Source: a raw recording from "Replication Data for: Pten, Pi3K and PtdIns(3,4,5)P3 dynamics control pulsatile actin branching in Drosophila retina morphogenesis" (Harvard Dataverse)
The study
The authors film living Drosophila retinas (pupal, inferred) by confocal microscopy, comparing wild-type eyes with pten, Pi3K21B and Rac mutants, Rac1 overexpression and Pi3K-CAAX clones, using reporters of junctions, F-actin, myosin II, Abi, PIP3, Rac1, Pi3K and Pten. Pi3K makes the membrane lipid PIP3; Pten removes it.

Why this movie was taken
It is one of three wild-type recordings listed with this reporter pair, part of a raw-data collection and not chosen for what it shows. Green: ubi-Pi3K21B::GFP (Pi3K regulatory subunit). Magenta: GMR-driven Lifeact::Ruby (F-actin). Overlap is white; channel identity is inferred. The view is face-on: each ommatidium has four cone cells inside two primary pigment cells, surrounded by lattice cells and bristles. 112 frames, 60 s apart, 0 to 111 min; 0.177 µm per pixel as recorded, then downscaled. No stimulus is recorded; exact age is unknown. Stacks were z-aligned, smoothed, projected and drift-corrected, so depth is lost and black margins are padding. The eye is curved and the slab thin: dark areas or fading may reflect focus or bleaching, and whole-field jumps are probably movement.
Question the movie was meant to answer (inferred): where are the Pi3K subunit and F-actin in the wild-type retina, and does either change over time, and if so, how are they related?

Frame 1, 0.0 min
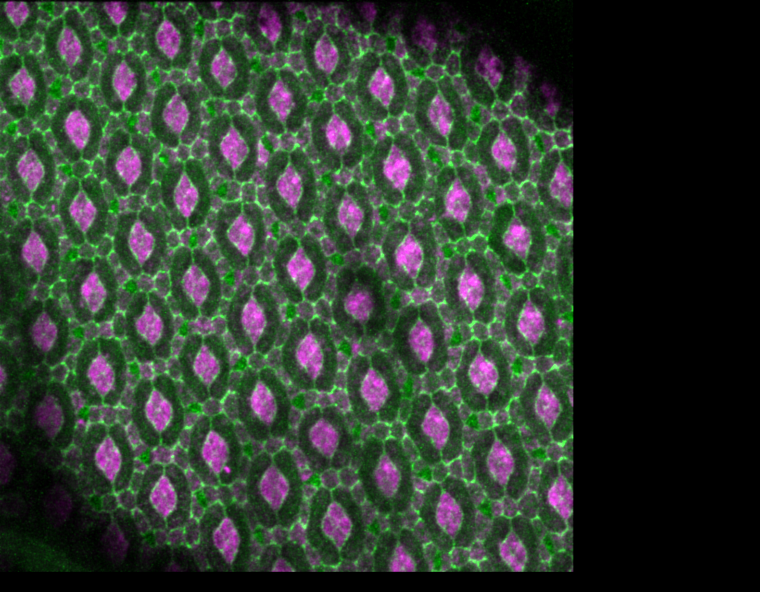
The pupal fly retina is an epithelium that is building a precise lattice. In each ommatidium, four cone cells sit inside two primary pigment cells, while lattice cells and bristle groups fill the space between units. In other work, pulses of apical actomyosin and alternating contraction and growth of lattice contacts shape the lattice cells by about 40 h of pupal life (reviewed in PMC12848579). Pi3K21B is the adaptor that brings the Pi3K catalytic subunit to activated membrane receptors. There the enzyme makes PIP3, which can promote Rac-driven actin assembly and which Pten removes. The movie asks whether the adaptor's position changes with F-actin as contacts remodel; it reports where the adaptor is, not PIP3 itself.

The primary cells already enclose the cone clusters, but many small lattice cells still lie between units, in places more than one abreast, so lattice refinement is probably unfinished. Pi3K21B outlines cell contacts, with uneven, brighter stretches among the lattice cells and thinner lines around the cones and at primary–primary contacts. It also fills scattered small cells that carry almost no Lifeact; they recur beside ommatidial corners and are probably the bristle groups, in which the GMR driver seems to be off. Lifeact is strongest across the cone cells, weaker within lattice cells and faint in primaries, although GAL4 expression may differ by cell type, and actin of the photoreceptors just below the cones could add to their signal. One frame cannot show whether the bright contacts are pulsing or stable.

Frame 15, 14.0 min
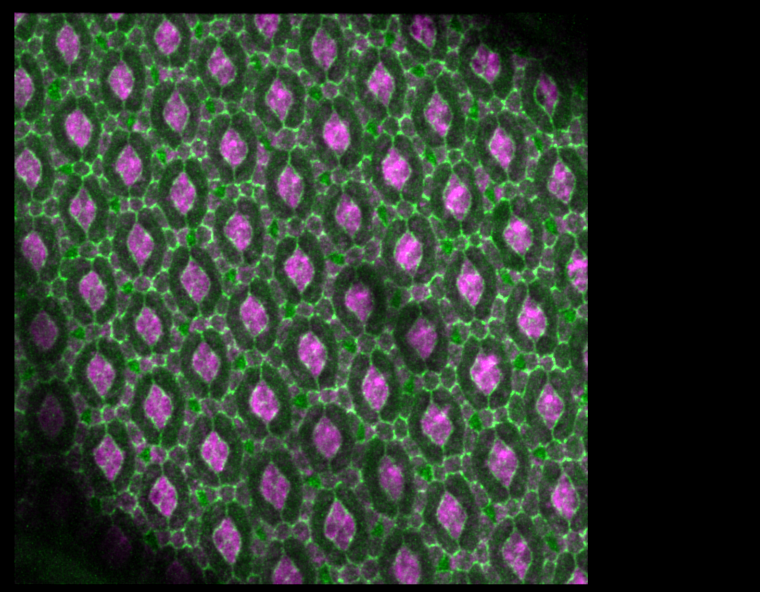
The lattice cells keep their overall arrangement for these 14 minutes while their contacts stay active locally. I can follow no clear cell loss or neighbour exchange, so refinement is slow compared with this interval. Pi3K21B remains enriched along lattice contacts, about 1.6 to 1.7 times its local level, but its bright stretches vary from frame to frame. Where a contact between two lattice cells can be followed, Pi3K21B and Lifeact tend to rise and fall together, though weakly (average correlation about 0.3). This fits an adaptor that exchanges at lattice membranes where actin also turns over, but it does not show which leads. The filled small cells stay filled, so that pool is a stable feature of those cells.

The cone cells reorganise F-actin within fixed outlines. One cluster, near the two dim ommatidia, holds a bright Lifeact patch at one end from the start, and the patch broadens at 10–14 min without matching Pi3K21B enrichment. Cone actin probably turns over without needing local adaptor accumulation. One ommatidium is dim in both reporters; the eye drifts slowly through the imaged field while the dim patch keeps its place in that field, so the loss is one of imaging, not signalling.

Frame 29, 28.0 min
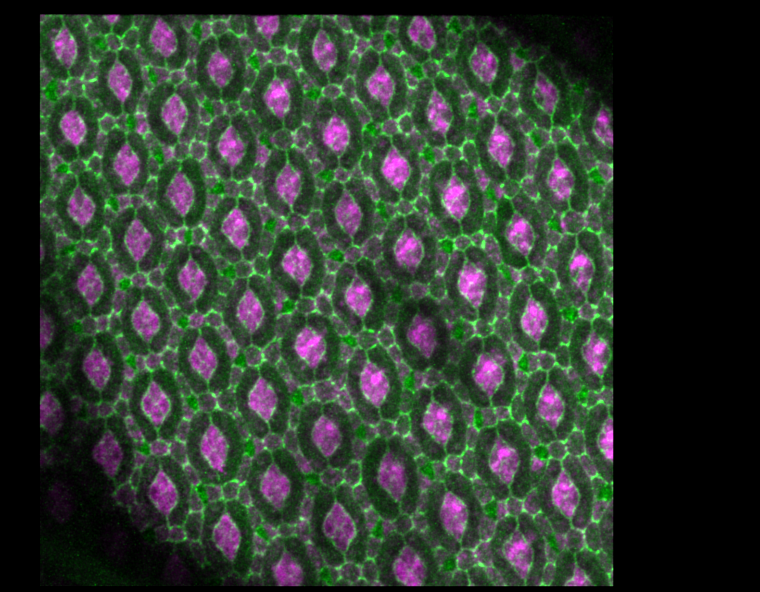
The cone cells keep off-centre Lifeact patches for longer than a brief pulse would last, within nearly constant outlines. In the cluster noted earlier, the patch stays at the same end of the cluster through 28 min. A cluster diagonally next to it also carries a patch at that end; its contrast grows until about 22 min, and the patch slides sideways toward a neighbouring cone cell by 25 min. Other clusters change at unrelated times, which suggests local actin assembly and turnover within each unit, not one retina-wide pulse. Pi3K21B shows no obvious matching accumulation at their borders, so I see no simple coupling there, though weak or delayed coupling could be missed.

The lattice cells retain Pi3K21B along their contacts, with bright stretches still varying locally, but I can follow no definite neighbour exchange or cell loss. The weak tendency of Pi3K21B and Lifeact to rise together at these contacts continues, so adaptor and actin do vary together there more than in the cones. One of the two dim ommatidia regains its contact outlines and Lifeact by 26–28 min, as the drifting tissue carries it out of the field-fixed dim patch that now covers its neighbour.

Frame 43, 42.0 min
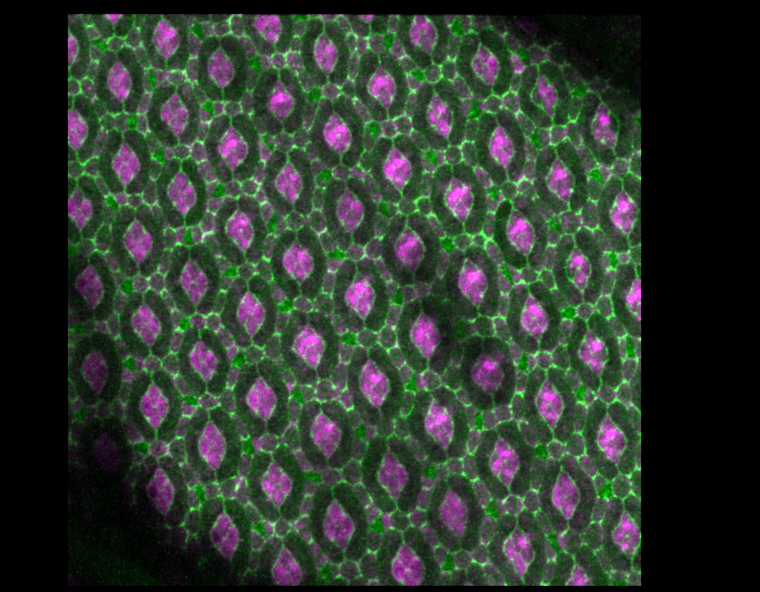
The lattice cells still show no definite neighbour exchange or loss over these 14 minutes. Their apical outlines swell and shrink around a steady mean, which fits pulsing cells in a lattice that is no longer gaining or losing members. Pi3K21B stays enriched along their contacts, and its brightest stretches keep shifting locally. The adaptor's preference for lattice membranes is therefore a lasting property of the wild-type tissue, even if its amount at any one contact varies.

The cone cells keep F-actin unevenly placed. In one cluster beside the dim region, Lifeact forms an arc toward one end of the cluster, around a weaker centre, from 28 to 40 min; it looks more compact at 42 min but is still bright in the same place. I see no matching Pi3K21B change at its borders, which again suggests lasting local actin assembly without obvious adaptor recruitment.

The ommatidium that had stayed dim regains Lifeact and cone outlines by 40–42 min, while its diagonal neighbour gradually loses its Pi3K21B outlines from about 33 min and keeps only a Lifeact patch. The tissue is drifting past a dim band that stays put in the imaged field, at about one ommatidial spacing every half hour, so the units need not change actin, adaptor or height to fade in turn.

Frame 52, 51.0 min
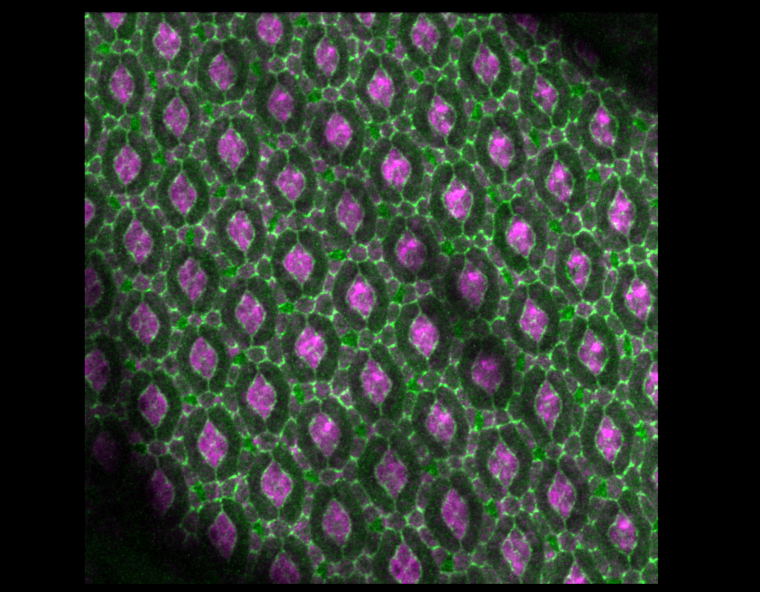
The lattice cells keep their neighbours as far as I can follow, and their contacts retain Pi3K21B while the brightest stretches keep varying. Another nine minutes without a clear loss or exchange suggests that local adaptor fluctuations need not lead to a completed rearrangement.

The cone cells continue to redistribute F-actin. In the cluster of the dimmest ommatidium, the end patch that it has carried since the start of the movie is distinct at 42–46 min, then spreads and weakens by 50–51 min. A patch lasting this long is more likely a maintained actin structure than a single pulse. Actin disassembly or dispersal could end it, but Pi3K21B outlines are poor there throughout, so this cluster cannot test coupling between the two, and sampling at a different level may contribute.

The ommatidium diagonally next to it also loses Lifeact intensity and cone outlines, mostly from 48 min, while the one between the dim units regains clearer primary-cell borders. Both reporters fade and return together as each unit drifts into and out of the same dim part of the field, so this is not a signalling change.

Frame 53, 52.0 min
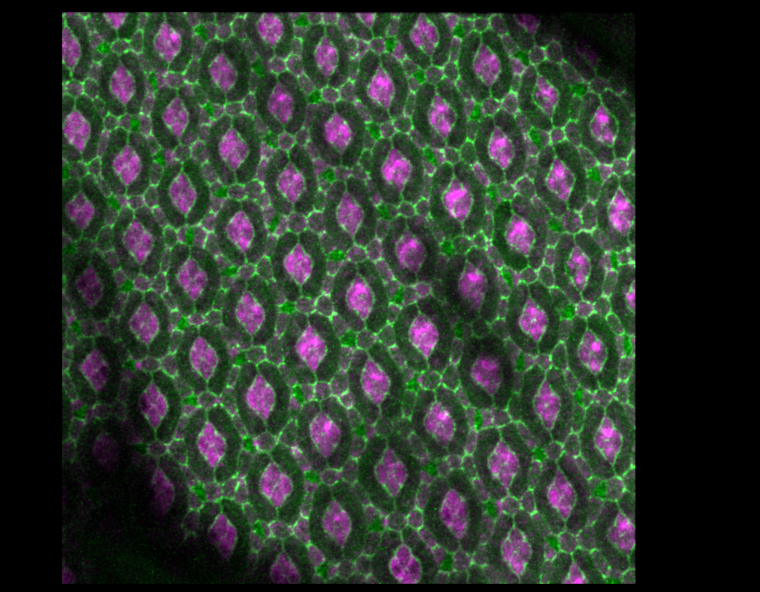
The retina shows no clear biological change in this minute. The recorded area jumps sideways relative to the tissue, but the ommatidia keep the same spacing and the lattice cells the same neighbours. Such a uniform displacement fits movement or recentring of the eye, not a contraction or rearrangement, which would alter cell shapes and distances.

The jump brings more ommatidia into view on one side. Their cells repeat the established pattern, with Pi3K21B along lattice contacts and in scattered, probably bristle-group cells, and Lifeact strongest in the cone cells. The two reporters are therefore arranged alike in these units too.

The cone cells keep their main Lifeact patches, including the compact bright spot in a cluster toward the newly cropped side. These actin-rich regions outlast one minute, consistent with the slower redistribution noted earlier. Small brightness differences at lattice contacts and in the dim units are within frame-to-frame variation, so they reveal no new coupling.

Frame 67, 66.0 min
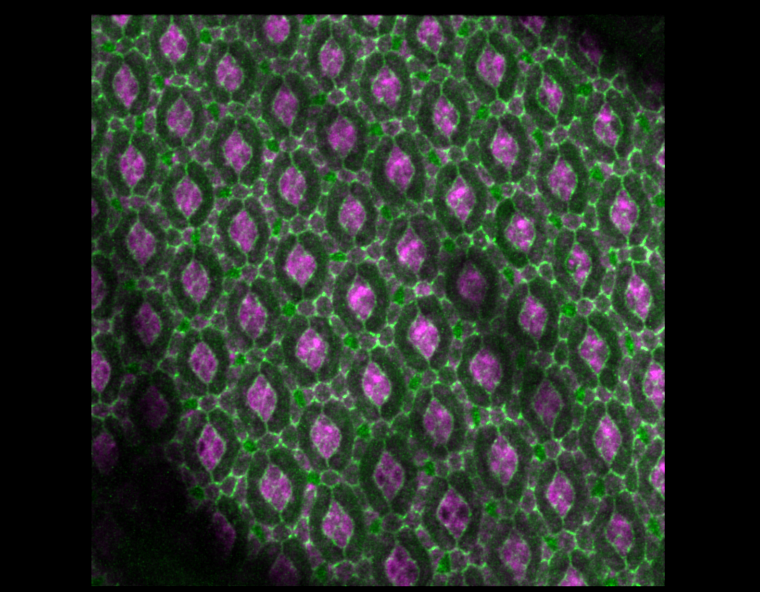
The lattice cells keep their arrangement for another 14 minutes, with no neighbour exchange or loss that I can follow. Their contacts retain Pi3K21B in varying bright stretches, so the adaptor stays enriched on a slowly remodelling lattice.

The cone cells continue to redistribute apical F-actin. The compact Lifeact spot noted at 52 min remains distinct until about 63 min and then weakens, without matching Pi3K21B recruitment; it marks actin that is locally maintained for ten minutes or more before it turns over. A cluster near the lower edge develops darker cell centres by 61–66 min. There the cytoplasmic Pi3K21B signal drops in the same cells as Lifeact, so the section has probably moved to a level that misses their filled cytoplasm, and the change need not be a loss of actin.

The most strongly dimmed ommatidium regains cone outlines by 54–61 min, while its neighbours on either side fade after about 57 min. Lifeact persists as a rounded haze where junctional Pi3K21B is lost, as expected if the slab misses the junctions. The dim band still keeps its place in the imaged field as units drift through it, so these opposite changes do not report signalling or displacement of single units.

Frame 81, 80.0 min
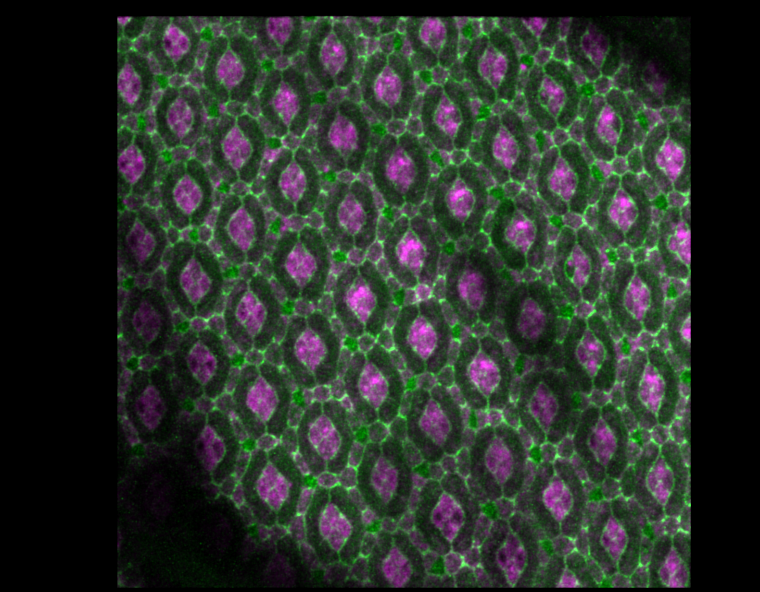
The lattice cells keep their neighbours as far as I can follow, and their contacts remain enriched in Pi3K21B. One small group, between ommatidia just below the dim region, holds strong Pi3K21B throughout these 14 minutes while individual contacts within it brighten and dim in turn. The group therefore keeps its adaptor even as the adaptor moves between its contacts. Lifeact in the group changes little. Across the lattice contacts that can be followed, the two reporters still tend to rise together weakly, with no visible lead by either, so the adaptor may gather where actin is assembling, but the order is not shown.

The cone cells continue to differ in their apical F-actin. The darker cell centres persist in the cluster near the lower edge and also appear in its neighbour by 78–80 min. Pi3K21B drops in the same centres, most often in the two flanking cone cells, and adjoining units are affected together, so a regional change in the level sampled is likelier than actin rearrangement.

The dim ommatidium partly regains Lifeact by 78–80 min, while its diagonal neighbour loses cone outlines progressively from about 71–75 min. This again fits tissue drifting past a fixed dim band, with no evidence of a signalling wave.

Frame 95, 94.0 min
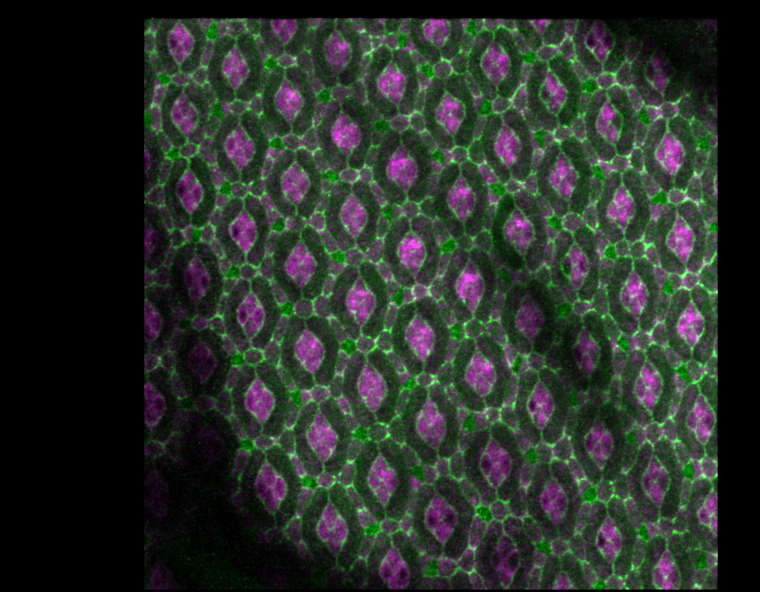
The cone cells show why actin change and sampling level are hard to separate. In the upper dim ommatidium, Lifeact strengthens from about 87 min and cone outlines are clear by 92–94 min, while the central one stays dim and its lower-right neighbour fades in both reporters from 89–92 min. These units are moving through the same field-fixed dim band. The unit below the central one regains outlines by 87 min, and a dark centre becomes visible in one of its cone cells as the junctions sharpen. Dark centres now occur in roughly a third of clusters, mostly toward the edges of the visible tissue, and Pi3K21B is low in them as well as Lifeact. A different apical–basal level through the cone cells explains this better than loss of actin alone. Several units beside the dark lower margin also fade, as a shifting curved tissue would.

The lattice cells still show no clear neighbour exchange or loss. The group below the dim region keeps Pi3K21B at about twice the local level from 80 to 94 min. It looks weaker at the end only because the whole neighbourhood fades, so adaptor enrichment at a lattice group can last throughout the interval without a change of neighbours.

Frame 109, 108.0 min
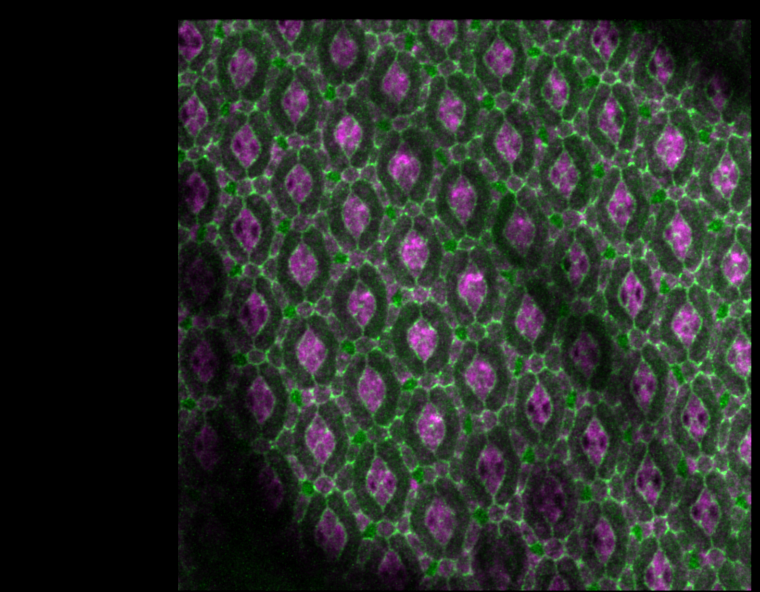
The cone cells show hollow patterns in more clusters, spreading through units beside and below the dim region from about 98–101 min until around two in five clusters have them. The dark centres lie mostly in the two flanking cone cells, and cytoplasmic Pi3K21B is missing there along with Lifeact while the cone outlines remain sharp. A retreat of F-actin to the cortex would not remove the adaptor, so the section probably passes a level where those cells hold little of either protein, perhaps at an organelle. Sister wild-type eyes show the same hollows at the sloping rim and almost none at the centre, which supports this reading. In contrast, a cluster beside the dim band keeps its bright end patch of Lifeact through 108 min without obvious Pi3K21B recruitment, so some cone actin stays asymmetric throughout.

The central dim unit regains cone outlines by 103–108 min while its lower-right neighbour loses them from about 99 min, and two units near the lower edge also fade in both reporters, as the tissue drifts past a dim band and margin fixed in the field.

The lattice cells show no definite exchange or loss, and Pi3K21B and Lifeact still vary together weakly at their contacts, so single bright spots add little to the case for coupling.

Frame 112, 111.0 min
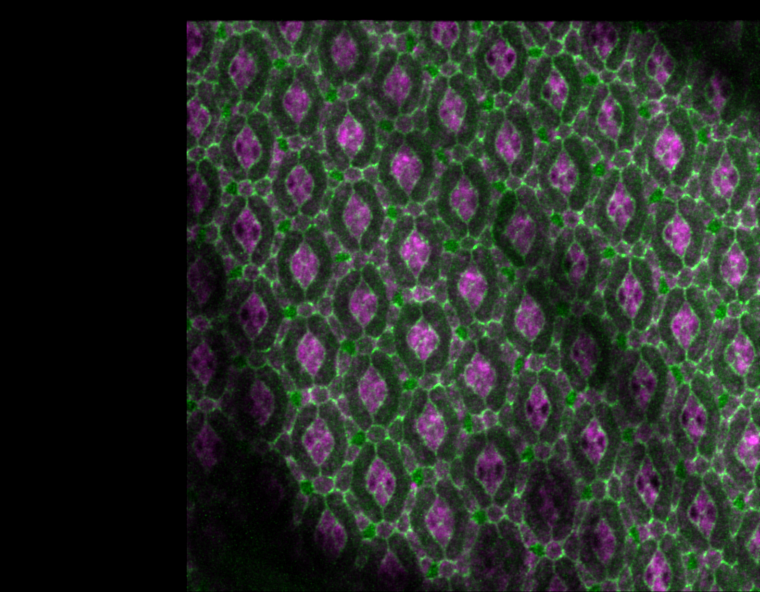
The lattice cells end the recording with no clear exchange or loss over these three minutes, and Pi3K21B remains enriched at their contacts. The cone cells keep their F-actin pattern: the end patch of Lifeact noted at 108 min is still distinct at 111 min, without obvious Pi3K21B recruitment. The hollow cone patterns persist with sharp outlines in both reporters, while a unit beside the dark lower margin fades in both, again fitting the level and part of the eye being sampled.

Across the movie, Pi3K21B marks lattice contacts persistently, though its amount at individual contacts varies, whereas Lifeact is strongest in the cone cells and forms off-centre patches that last from minutes to tens of minutes. At lattice contacts the two reporters rise and fall together weakly but consistently, within the same minute as far as this sampling can tell; in the cones this link is weaker. Such co-variation is compatible with adaptor recruitment where actin assembles, but it does not show cause, and adaptor position alone does not reveal PIP3 production.

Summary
The wild-type retina holds a nearly fixed lattice while its membranes and actin remain active. In other work, lattice contacts alternate between actomyosin contraction and growth (reviewed in PMC12848579). Pi3K21B brings Pi3K to membrane receptors, where PIP3 can promote Rac-driven actin assembly.

Across 0–111 min, I could follow no definite neighbour exchange or cell loss. The 66 lattice cells that could be followed throughout fluctuated in apical area by about a fifth, with no net shrinkage. Lattice contacts kept Pi3K21B at about 1.6 to 1.7 times its local level, in bright stretches that varied over a few minutes; one group stayed at about twice the local level from 62 to 102 min. Cone cells held off-centre Lifeact patches: one from the start to about 50 min, an arc from about 24 to 50 min, and a compact spot until about 63 min. Hollow cone centres rose from under a tenth of clusters before 56 min to about two fifths after 98 min.

The dim patch and dark margin stay fixed in the recorded field while the eye drifts through them at about one ommatidial spacing every half hour. Units that fade and return in turn therefore do not report a signalling wave.

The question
Partly answered. Location is clear at 0, 42, 52, 94 and 111 min: Pi3K21B outlines lattice contacts, more thinly marks cone and primary–primary borders, and fills scattered small cells that lack Lifeact. Lifeact is strongest in the cone cells, weaker in lattice cells and faint in primaries, although GAL4 expression may contribute.

Both vary over time, and at lattice contacts they are weakly related. In 32 contacts followed through the movie, Pi3K21B and Lifeact rose and fell together (average correlation 0.31, against zero for mismatched contacts), with no lead visible at one frame per minute. Two sister wild-type eyes gave 0.33 each. The link was weaker at cone–cone contacts (0.05 to 0.15), and Lifeact in the neighbouring cell interiors followed contact Pi3K21B only weakly (0.11), so shared focus alone is unlikely to explain it. Pi3K21B also tended to be denser when contacts were shorter, but this held in cones too and was weak in the sister eyes, so it may be geometric. Most of the variation in each reporter is unexplained by the other, cause and order are not shown, and PIP3 was not imaged.

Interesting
Small cells, probably of the bristle groups, stay filled with Pi3K21B and carry almost no Lifeact. They may hold more adaptor than their membranes can bind, or express the ubiquitous transgene more strongly; the missing Lifeact suggests that the GMR driver is off there. The pattern is certain, the cell identity moderately so. Bristle-lineage markers and an endogenously tagged Pi3K21B, compared with free GFP, would test this.

Cone Lifeact is brighter toward the same end of the cluster in all three wild-type eyes, and patches appear independently in different units. This suggests a reproducible, locally controlled actin asymmetry, with moderate confidence; actin of the photoreceptors just below is an alternative. Cone-only Lifeact in staged retinas, followed with PIP3, Rac-activity and myosin II reporters, would separate these, and acute Pi3K or Arp2/3 inhibition would test what drives it.

Cone cells show hollow centres mostly in the two flanking cells, and both reporters are missing there. The same pattern appears at the rim of the sister eyes at any time, so the level of section is the likelier cause and actin moving to the cortex is unlikely to be needed. Full z-stacks with an apical and a nuclear marker would settle what fills the hollow.

